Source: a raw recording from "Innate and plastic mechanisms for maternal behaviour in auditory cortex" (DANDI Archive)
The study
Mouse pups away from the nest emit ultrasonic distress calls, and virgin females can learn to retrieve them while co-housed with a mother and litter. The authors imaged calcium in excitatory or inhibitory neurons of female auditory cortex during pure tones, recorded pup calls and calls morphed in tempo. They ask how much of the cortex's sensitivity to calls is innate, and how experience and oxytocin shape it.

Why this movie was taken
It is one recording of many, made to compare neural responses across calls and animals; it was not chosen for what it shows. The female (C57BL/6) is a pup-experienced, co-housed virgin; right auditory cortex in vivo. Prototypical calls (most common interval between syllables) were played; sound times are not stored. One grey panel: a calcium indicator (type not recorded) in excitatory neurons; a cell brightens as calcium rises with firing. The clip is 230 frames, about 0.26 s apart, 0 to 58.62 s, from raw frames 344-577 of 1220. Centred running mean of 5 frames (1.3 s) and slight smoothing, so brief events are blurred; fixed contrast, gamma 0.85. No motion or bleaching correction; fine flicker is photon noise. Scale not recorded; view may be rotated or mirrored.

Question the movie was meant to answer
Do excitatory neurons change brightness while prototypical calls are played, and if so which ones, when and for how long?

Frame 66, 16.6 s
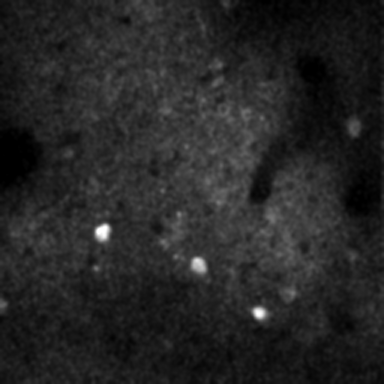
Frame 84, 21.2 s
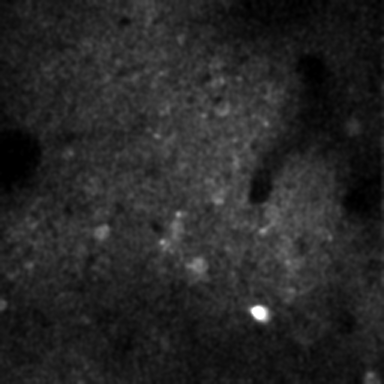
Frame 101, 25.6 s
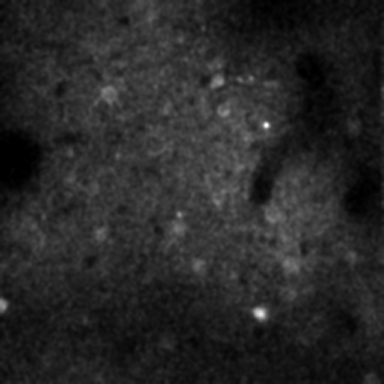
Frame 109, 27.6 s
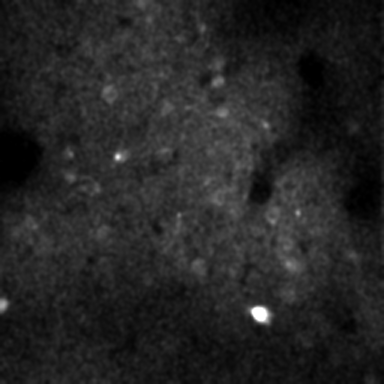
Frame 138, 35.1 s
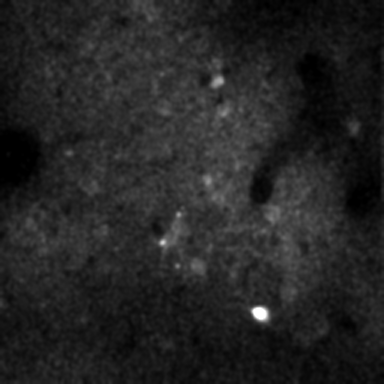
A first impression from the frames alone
The same puncta and the same neurite light up again about 41 s apart, each time with a rise in the diffuse glow. Seen: at 14.8 s and again at 56.1-56.8 s, puncta appear at matching positions while the diffuse glow is raised, and the curved neurite is visible both times. The neurite also appears near 26.6-27.6 s during the third glow event, but there the puncta near the vessel's end do not stand out and other spots light instead. The tissue moved and returned between the first and last events, so the match also shows that the plane was largely restored. Known: an axon or dendrite shows as separate beads where it crosses a thin optical plane. Inference: either one neuron's beaded process fires in each bout, or a fixed set of inputs is recruited again, so the bouts would have repeatable members rather than a uniform rise. The notes recorded the bouts but not this match.

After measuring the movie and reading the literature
Three small dots flash together, twice
Three tiny spots in a mouse's auditory cortex lit up together at the same places, to within about a pixel, twice about 42 seconds apart, probably because they are beads on one or two thin nerve processes that fired again, although no connecting process was seen.

Two tests that would settle the cause cannot be run here: tracing a shaft between the puncta in a z-stack, and aligning events to sounds. What follows is therefore a confirmed coincidence and an inferred cause.

Seen: in 2 events, near 14.8 s and 56.5 s, puncta A, B, C and the bulb N of a curved neurite brighten at the same pixels, within 1.2 px after registration. A and C do so only then; B has a further blip during tissue motion, and N a further event near frame 104. Among 203 transient spots, A, B and C are each other's best match in 6 of 6 directed comparisons, with r .73-.76 against a shift maximum of .42.

Focus, averaging and excerpting: static structure stays at .78-.84 of its neighbours, against .54-.61 in the motion window, and C's raw brightness stays near rest while a spot 8 px away is bright. The running mean blurs time by about 1.3 s but cannot create spots at matching places. The clip covers a fifth of the recording, so how often this happens is unknown.

Other recordings: two show the same field. The full triad recurs in 0 of 2. In 488, B and C alone flash together once, mutual best or second best of 205 spots. In 490, events of this size would have reached z 16-29 and nothing exceeded 3.9 for A, B or C, so they were silent or out of plane.

Explanation: B and C are probably beads of one process (about 65%); A may belong to it (about 40%). Bouton-specific transients on one traced corticostriatal axon make A's absence ordinary, but it could equally be another process. N strongly fires without C, so it is probably separate. This is less clean than I first stated: outside the events B correlates with N (.46, null maximum .19) and not with C (-.18), and A or B rises weakly near some N events in 488. That favours some shared drive beside shared processes.

The broader inference, bouts with repeatable members, is weak. Only 2 of 12 glow peaks carry the triad, a fourth punctum joins once, and the set does not recur elsewhere. The glow was high at both events (shift chance .013), but being near a glow peak is not significant (.26).

Nearest known work is PMC12488484, with PMC6974354 for branches of one neuron. Nothing general is left as new. The source paper could not be opened. This is a real but ordinary observation in one field of one mouse.

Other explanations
1) Separate inputs or cells recruited together by shared drive, e.g. one call. For: N, and weakly A or B, rise together in several bouts; the glow is high at both events. Against: only 2 of 12 glow peaks recruit A-C, H drops out, A-C do not recur as a set in 2 of 2 other recordings. About 20%. 2) Focus or lateral shift. Static structure around the puncta, events against quiet or neighbouring windows, .78-.84; the real motion window gives .54-.61, so the measure detects movement. Raw C stays near rest (76, quiet 60-69) at f101-106 while a spot 8 px away is 185; events give C 124 and 155. The vessel/glow ratio changed in opposite directions in the two events, which does not fit one focus shift. A sub-plane shift is not fully excluded. About 4%. 3) Noise, averaging or display. Running mean (5 frames) blurs and makes nearby times look joint, but cannot move signal between pixels 24 to 95 px apart or create spots; it limits timing to about 1.3 s. Amplitudes 10-17 noise units. Excluded as cause of the spots. 4) Repeated frames: the rest of the field differs, judged by eye. 5) Excerpting: the clip is 234 of 1220 raw frames, so the recurrence rate is unknown.

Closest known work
Nearest opened: PMC12488484: boutons on one axon share most calcium transients but some are bouton-specific; same: beads firing together with drop-out; differs: striatum, motor task, visibly traced axons. PMC6974354 (opened): sibling tuft branches of one V1 L5 neuron correlate at about .92, another neuron's branch .13; differs: sparse label, traced dendrites. Our .73-.76 lies below .92, without matched noise. PMC5519560 (opened): coherent neuropil modulation; covers glow, not beads. PMC12685297 (opened): repeated sounds recruit differing ensembles in auditory cortex; somata. PMC8376248 (not opened, abstract): stable ensembles over weeks; somata. PMC5792425 (opened) and PMC8387235 (opened): no bead coactivity found. Left as new: nothing general, only this example.

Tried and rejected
My earlier statement that the puncta share no activity outside the events: wrong for B-N and marginally A-B. My earlier ranking of tied pixels was circular, as the puncta made the template; replaced by a check. C's darkness beside a bright spot was first judged on surround-subtracted values, which that neighbour can depress; repeated on raw values. 'Silent in 490 because of averaging': rejected by the power check. Whole-field matching as proof of an ensemble: soma edges and always-active cells dominate, other bout pairs also match. Onset order as a sequence: inside the averaging window, errors degenerate. First registration script failed on a module.

